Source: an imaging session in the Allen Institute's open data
# Cells for a grey screen and cells for a dark one in the middle layers of visual cortex

In the last minute of this recording the stimuli had finished and the screen apparently went dark. The visual cortex did not fall quiet. Forty-two otherwise ordinary neurons became more active than in any minute of the preceding hour, and most were still above baseline a minute later. As large a share of the population was active in the dark as during a film. Earlier, a plain grey screen had kept a different small group going for five minutes.

In this piece of cortex, then, a lit empty screen and a darkened one were distinct conditions, each with its own cells. They are the extreme cases of a pattern that ran through the whole hour: what was on the screen had a modest effect on how many neurons were active and a large effect on which ones.

## The circuit and the experiment

Signals from the eye pass through the thalamus to the primary visual cortex, where they arrive most densely in layer 4. Just below lies layer 5, whose larger neurons send the cortex's output to other areas and to structures beneath it. This session from the Allen Institute's V1 Deep Dive project imaged six planes, 338 to 418 µm deep, six times a second. That depth probably spans lower layer 4 and the top of layer 5, although no histology confirms it.

The mouse was a 105-day-old female whose excitatory neurons made GCaMP6s, a protein that brightens when a cell fires. Many cell bodies showed up in several planes, so their depths are approximate, and the 1,144 outlined profiles amount to about 570 neurons. Below, a cell is "active" when its fluorescence, averaged over a second, stands clearly above noise. Such a signal mostly reflects bursts or sustained firing and will miss many single spikes.

The mouse had no task. She was head-fixed and free to run, which she did 41% of the time. She saw drifting stripes (gratings) that either filled the screen or sat in a 30° window, scattered bright and dark spots, two sets of photographs, a two-minute film shown about eight times, and five minutes of uniform grey. All measurements come from this one session. Other work and guesses are marked as such.

## 1. Each kind of scene recruits its own minority

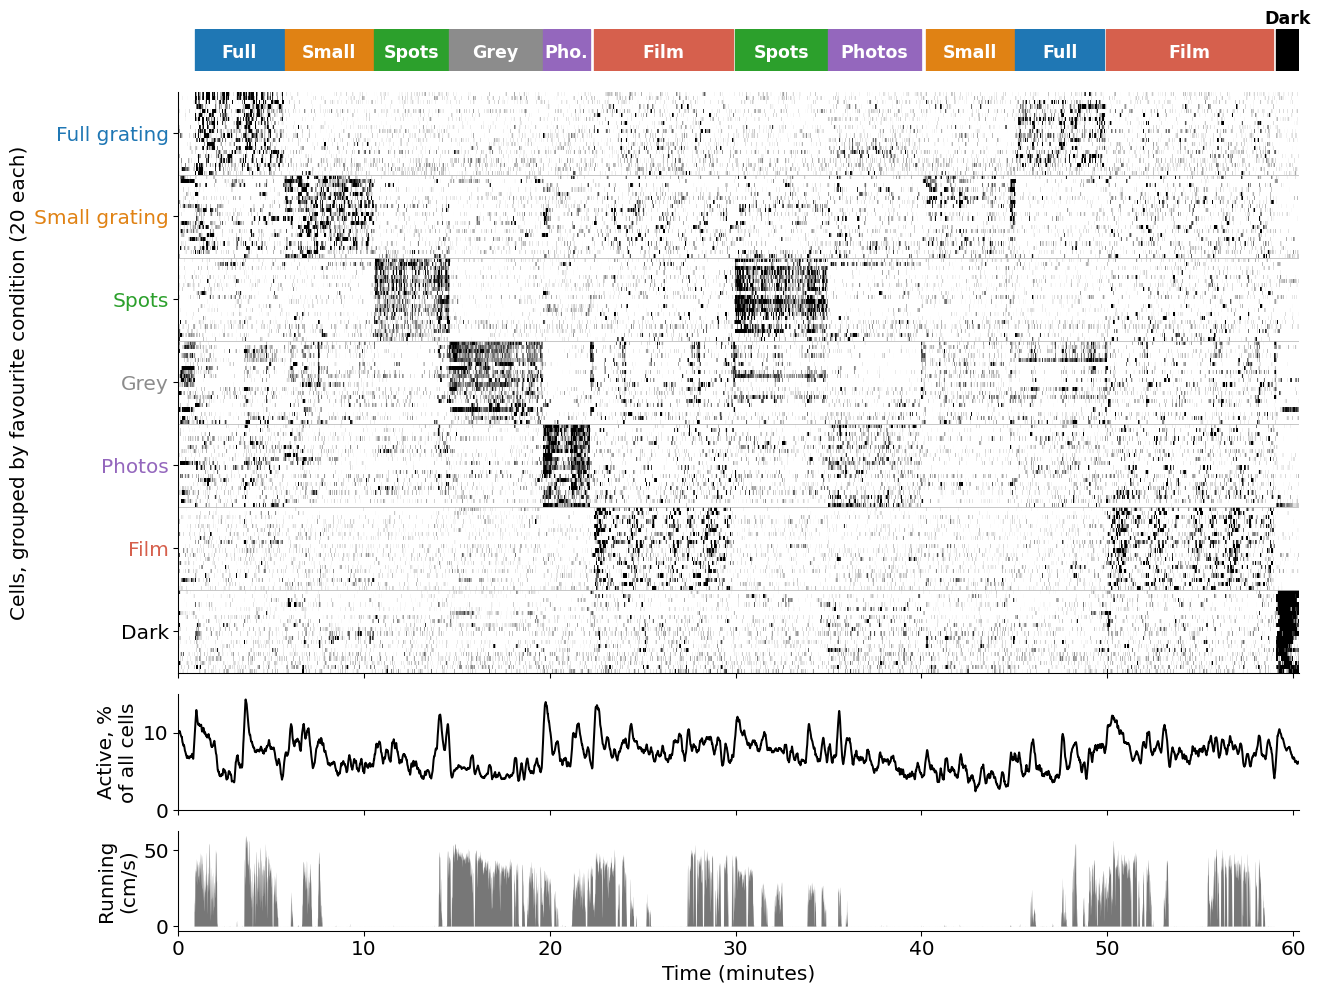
The figure shows the 20 most selective cells for each condition. They were chosen on the first block of that condition, so the later blocks are an independent test. Grey and darkness had only one long block each.

At a typical moment 7% of all neurons were active, and nine-tenths of the time the share lay between 3% and 11%. It averaged 5.1% on grey, 8.2% during the film and 8.4% in darkness. The median cell produced 0.8 large calcium events a minute, with a tenfold range between quiet and busy cells (0.24 to 2.5, leaving out the extreme tenths), perhaps partly because events are easier to see in bright cells. A typical event raised fluorescence, background glow included, by 27% and lasted 1.7 seconds at half height. One in a hundred exceeded 120%.

When a stimulus returned 19 to 44 minutes later, largely the same cells returned with it. The pattern of average activity across cells correlated at 0.73 to 0.91 between two blocks of the same stimulus, and at only 0.17 to 0.42 between different kinds of patterned stimulus. Slow drift in the recording could not bring the same cells back in this way. The two photograph blocks, one of 12 pictures and one of 118, fell in between at about 0.5. The pattern in darkness resembled none of the others, including grey (all within 0.15 of zero).

The probable mechanism is selective excitation working against shared inhibition. Each input favours a few cells, and these recruit inhibitory neurons that hold the rest down. Inhibitory cells were not recorded, so this is an interpretation.

## 2. A darkened screen switches on 7% of the cells

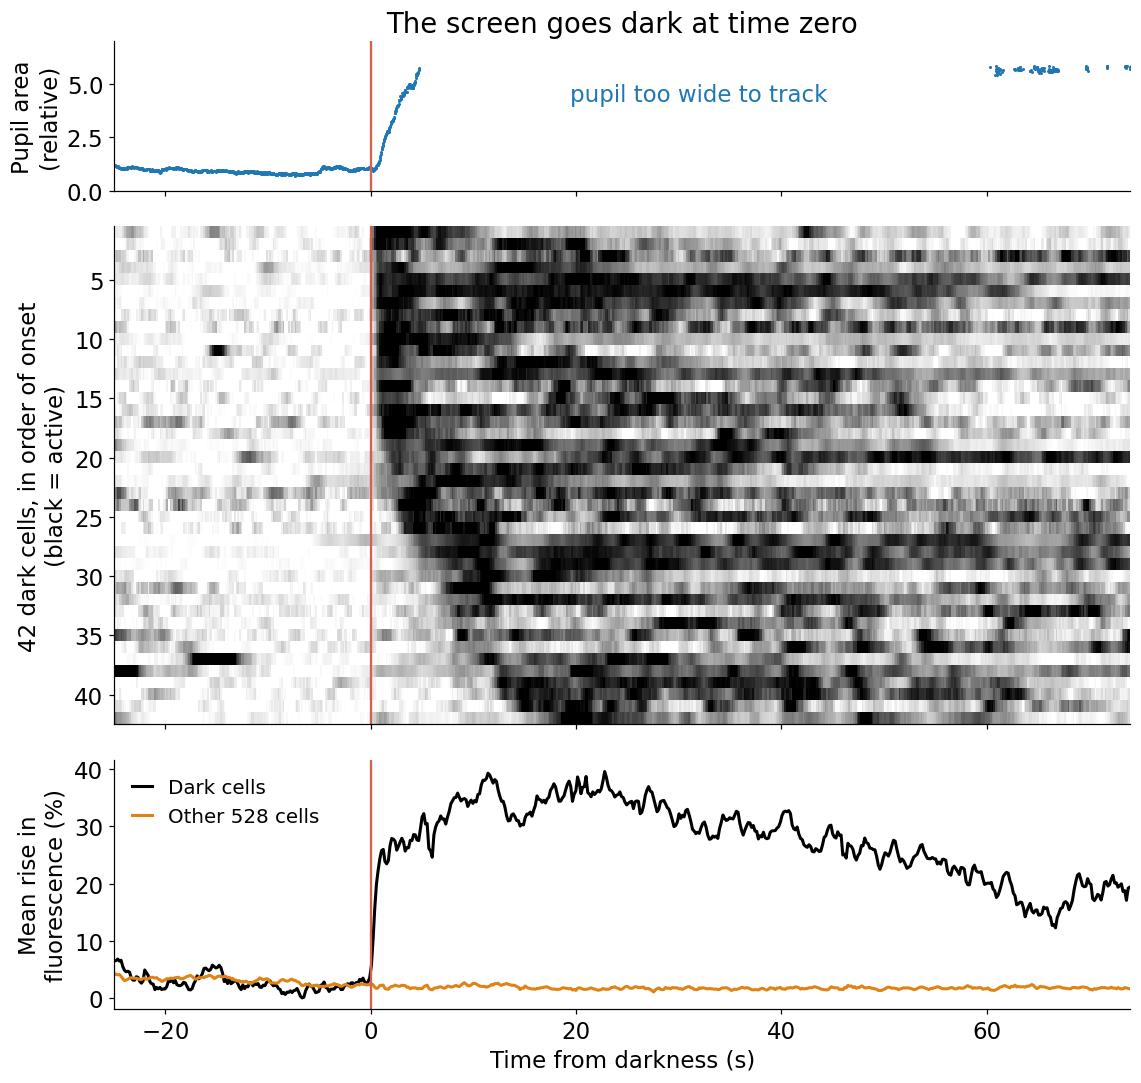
The darkness was not part of the logged protocol and is inferred from two signs. About eight seconds after the film ended, the background light reaching the microscope dropped abruptly in all six planes. The pupil then widened to nearly six times its area, far beyond anything seen during running. Imaging continued for another 74 seconds. How much light remained is unknown.

For 42 cells, the first minute of darkness brought a strong signal that exceeded every other minute of the session. For 26 of them it was more than double their previous best. An ordinary minute set such a record in two cells, and the closest rival, a minute of flashing spots while the mouse ran, did so in 29. The median dark cell was active 74% of that minute. In the preceding hour it had been active 4% of the time, like any other cell. In the dark its fluorescence stood 21% above baseline, and the strongest cell tripled in brightness.

The cells did not start together. Eighteen came on within a second, eight more within three seconds, and the remaining 16 joined after 4 to 16 seconds. The group's mean signal held near 35% between 10 and 30 seconds and then sank to 18%, with 28 cells still elevated at the end. This is far too long to be the afterglow of a single burst.

Twelve seconds in, the eye made its only jump of the dark period, which shows as a seam in the figure. The surrounding tissue brightened more than after any of 30 eye jumps on grey. Nine dark cells lost over half their signal and eight doubled theirs, against about four and two at later moments. Some of these cells may therefore have been responding to a dim, motionless scene that shifted with the gaze. Other work shows, however, that eye jumps drive this cortex even without input from the retina (Miura and Scanziani, 2022, PMC9534749).

Arousal is an unlikely explanation for the group's activity. With the screen lit, neither fast running nor the widest pupils lifted these cells much above their usual 2%. Running was not recorded in the dark, so a contribution from behaviour cannot be excluded. The rise is not an artefact of the changed background: 38 of the 42 cells grew brighter in absolute terms while the tissue around them dimmed.

One might expect these to be the cells that respond to dark spots. Mostly they were not. Ten had a mappable receptive field, the patch of the scene to which a cell responds, and eight of those answered only to bright spots. That matches the population as a whole, in which 88 mapped cells answered only to bright spots, 36 only to dark spots and 12 to both. A cell's response to a small brief spot therefore did not predict its response to lasting darkness.

The recording also seems to have begun in darkness, for seven seconds, and this gives only partial confirmation. Nine of the 42 were active then, against three in a typical seven seconds (p ≈ 0.02), and eight of the nine fell quiet once the screen lit. The other 33 were not active, and 13% of the remaining population was. A few dark cells may thus signal darkness itself, while most signal that the light has recently gone, or depend on what faint scene remains.

Other work shows that steady light level reaches this pathway. About 40% of light-responsive neurons in the mouse visual thalamus sustain their firing through a step of light (Brown and colleagues, 2010, PMC2998442). My guess is that the fast dark cells are driven by retinal pathways that signal dimming. The slow ones may follow the widening pupil and the retina's adaptation, or be released as light-driven inhibition fades.

## 3. Other cells prefer a lit, empty screen

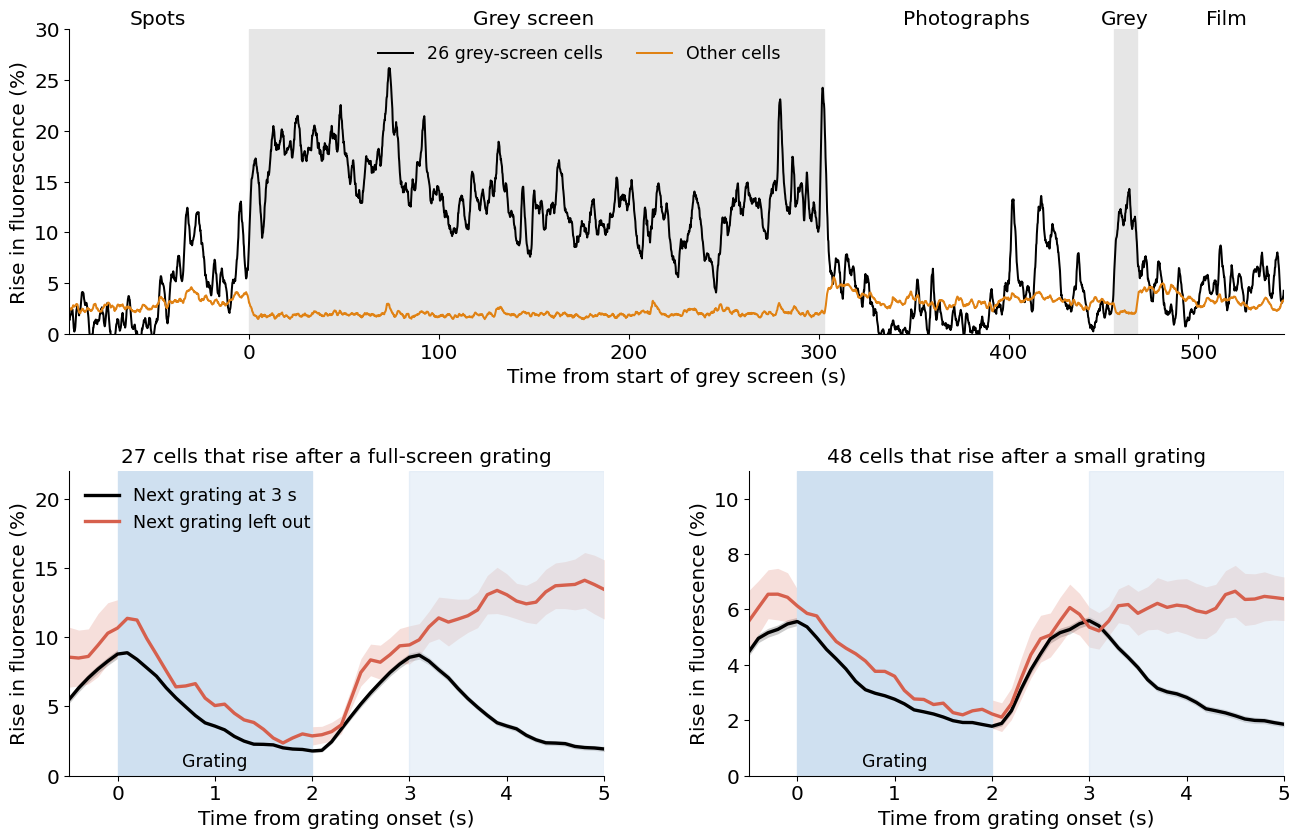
On the grey screen most neurons were nearly silent, but 26 (5%) were active for more than a third of the five minutes. Their activity dropped within seconds when photographs appeared.

The mouse ran through most of the grey period, so these could simply have been running cells. Two short pauses between other stimuli, when the screen was presumably grey, show otherwise. In one the mouse was running, and the cells were active 43% of the time. In the other she was still, and they were active 36% of the time, against 3% for other cells. During photographs they managed only 13% with running and 10% without. Running helped them, but the screen mattered more.

Most also needed light. In darkness they were active just 15% of the time, and only three of them were also dark cells, about the two expected by chance. Patterns did not always silence them: one 14-second passage of the film tripled their mean signal. That passage may contain a featureless region, but the film was not available to check.

These cells resemble the "suppressed-by-contrast" neurons known from the retina, thalamus and visual cortex, whose firing falls whenever contrast appears (reviewed by Jacoby and Schwartz, 2018, PMC6119723). They could inherit that behaviour from the thalamus, or be steadily driven cells that local inhibition shuts down whenever their neighbours respond. In either case, about two-fifths of what would be called spontaneous activity on a grey screen came from a specific minority for which grey was an effective stimulus.

## 4. The response to a grating's end is mostly a release

Each grating lasted two seconds and was followed by one second of grey. Sixty-three cells (11%) brightened reliably in that gap, 27 after full-screen gratings and 48 after small ones, with 12 doing both. They included half of the grey-screen cells. The count falls to 42 if less of the surrounding tissue's glow is discounted, so the weakest cases are uncertain.

Their signal reached half its rise 0.4 to 0.5 seconds after the grating vanished. It carried almost no trace of what had been shown: only two of the 63 cells distinguished the orientation of the preceding stripes.

On eight occasions for each grating size, the next grating was left out, as the lower panels above show. A brief response to the disappearance should then have decayed. Instead the signal stayed up, or kept climbing, for the full three seconds. Gratings of any orientation thus appear to hold these cells down, and the cells resume firing when the grating goes. Inhibition pooled from neighbours of all orientation preferences would do this. Some true rebound may be added, since after full-screen gratings the cells reached about one and a half times their level on prolonged grey.

## 5. Large gratings reach the deeper cells more readily

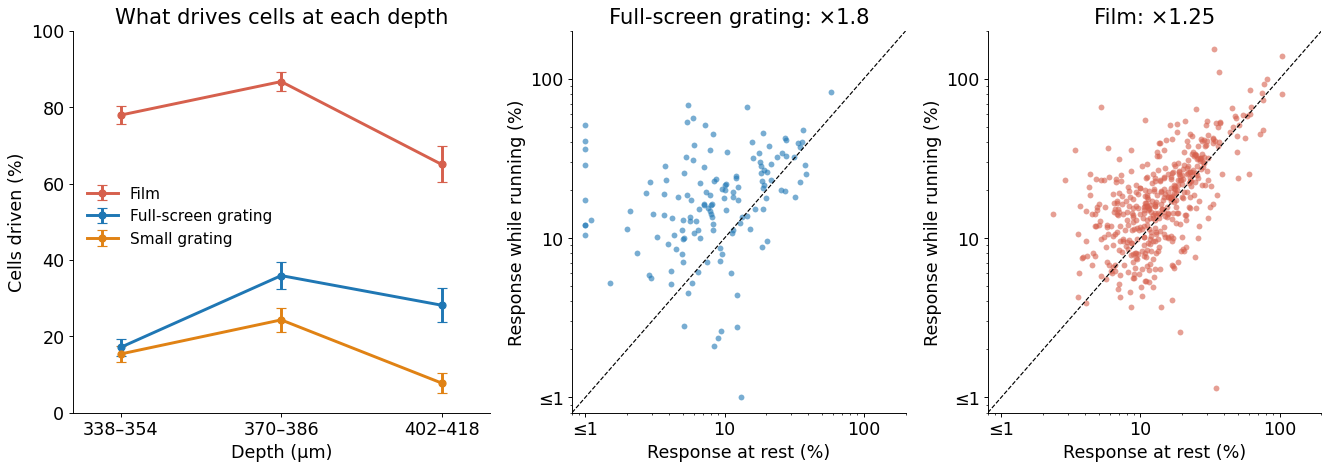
Full-screen gratings drew tuned responses from 143 cells (25%) and small gratings from 96 (17%). Only 35 cells were tuned to both. Cells tuned to the small grating kept just 42% of their response when the same stripes filled the screen, or 38% when the mouse was at rest for both. This is the familiar surround suppression, which other work attributes in part to somatostatin-expressing inhibitory neurons (reviewed in PMC3650670).

The balance shifted over only 80 µm of depth, as the left panel shows. From the upper to the middle to the lowest pair of planes, full-screen gratings drove 17%, 36% and 28% of cells. Small gratings drove 15%, 24% and 8%. Small spots also lost their hold in the deepest planes, where they revealed receptive fields in 11% of cells, against 26% and 28% above. The advantage of deeper cells for large gratings remained when the mouse was still: 5%, 15% and 17%, on about half as many trials.

Cell outlines were about a quarter larger in the middle planes than in the upper ones, or a tenth larger among cells with equally strong signals. A plausible reading is that the volume crosses from compact layer 4 cells, which favour local features, into layer 5 cells that gather input from a wider region.

Two things limit that reading. Signals were strongest in the middle planes and weakest in the deepest. Weak signals could hide responses to spots and small gratings, though they would not create extra responses to large ones. Also, only half of the mapped receptive fields were centred inside the small window, so many cells that seemed to prefer the large grating were probably just missed by the small one. Position in the visual map predicted a cell's preference better than depth did. Depth still mattered once position and signal quality were allowed for (p = 0.008).

## 6. The film reaches most cells, briefly

These gratings alone would suggest that nearly two-thirds of the neurons have no visual tuning. Yet 447 cells (78%) followed the film reproducibly across two blocks 28 minutes apart, with a median correlation of 0.61 between their two response profiles. They included 276 cells tuned to neither grating, and 30 of the 42 dark cells.

The typical film cell exceeded half of its peak response for only 5.5 of the 120 seconds. Different cells took different moments and together covered the whole film. One second of population activity identified the exact second of the film 83% of the time, using only the other block as a reference. Chance is below 1%.

The film and the darkness thus engaged equal shares of the population in opposite ways. In an average minute of film, only three cells were active more than half the time. In the minute of darkness, 39 were. The likely reason is that each cell needs a particular combination of features. A film supplies many combinations in quick succession, whereas a darkened screen supplies one and holds it.

## 7. Running boosts full-screen gratings more than the film

Running raised responses to a cell's preferred full-screen grating 1.8-fold, and 112 of the 143 tuned cells gained (middle panel above). The effect appeared in both blocks, at 1.5-fold and 2.0-fold. Responses to preferred moments of the film rose only 1.25-fold (right panel). Both gains exceeded anything obtained when the running record was shifted in time. The gap held within the 119 cells that responded to both stimuli, which gained 1.8-fold for gratings and 1.3-fold for the film. Responses to small gratings also rose only about 1.3-fold, though the mouse ran on just 18 of those trials.

The whole population identified the film's moments about equally well in both states, 84% of the time during running and 82% at rest. Smaller groups did benefit: 100 cells were right 53% of the time during running and 45% at rest. Running did little for most cells without a pattern to amplify. The grey period, when the mouse ran 90% of the time, had the lowest active share of any condition. Arousal without running had a weaker effect than running itself. At rest, a wide pupil went with roughly 1.2-fold larger responses to full-screen gratings, a gain at the edge of chance.

Other work finds that the effect of running depends on the visual context (Pakan and colleagues, 2016, PMC5030095) and that running weakens surround suppression (Ayaz and colleagues, 2013, PMC3661981). A full-screen grating suppresses strongly, so it may have the most to gain. A duller explanation may contribute too. The eye jumped two to three times as often during running, which would displace the film's details and could hide some of its gain.

## 8. Neighbours are barely more alike than distant cells

Apart from the gradual map of visual space, preferences formed no obvious clusters. Cells roughly 25 to 75 µm apart differed in preferred orientation by 45° on average, and cells more than 250 µm apart by 44°. Random pairing gives 45°. Their film responses were uncorrelated at both distances. With more of the shared tissue glow left in, the correlations were 0.04 and 0.03, so any preference for neighbours is slight.

Vertical separations of up to 80 µm made no consistent difference either. Only cells whose images nearly overlapped were clearly more alike, which mixed light can explain. The dark cells were scattered as well, lying about 33 µm from their nearest fellow, against 30 µm for randomly chosen cells.

This agrees with the known intermingling of preferences in mouse visual cortex, and suggests that a cell's role is set by the particular connections it receives. Within one small volume, neurons that mark a few seconds of a film sit beside neurons that fire on and off for minutes at an empty screen, and beside others that become most active when the screen goes dark.

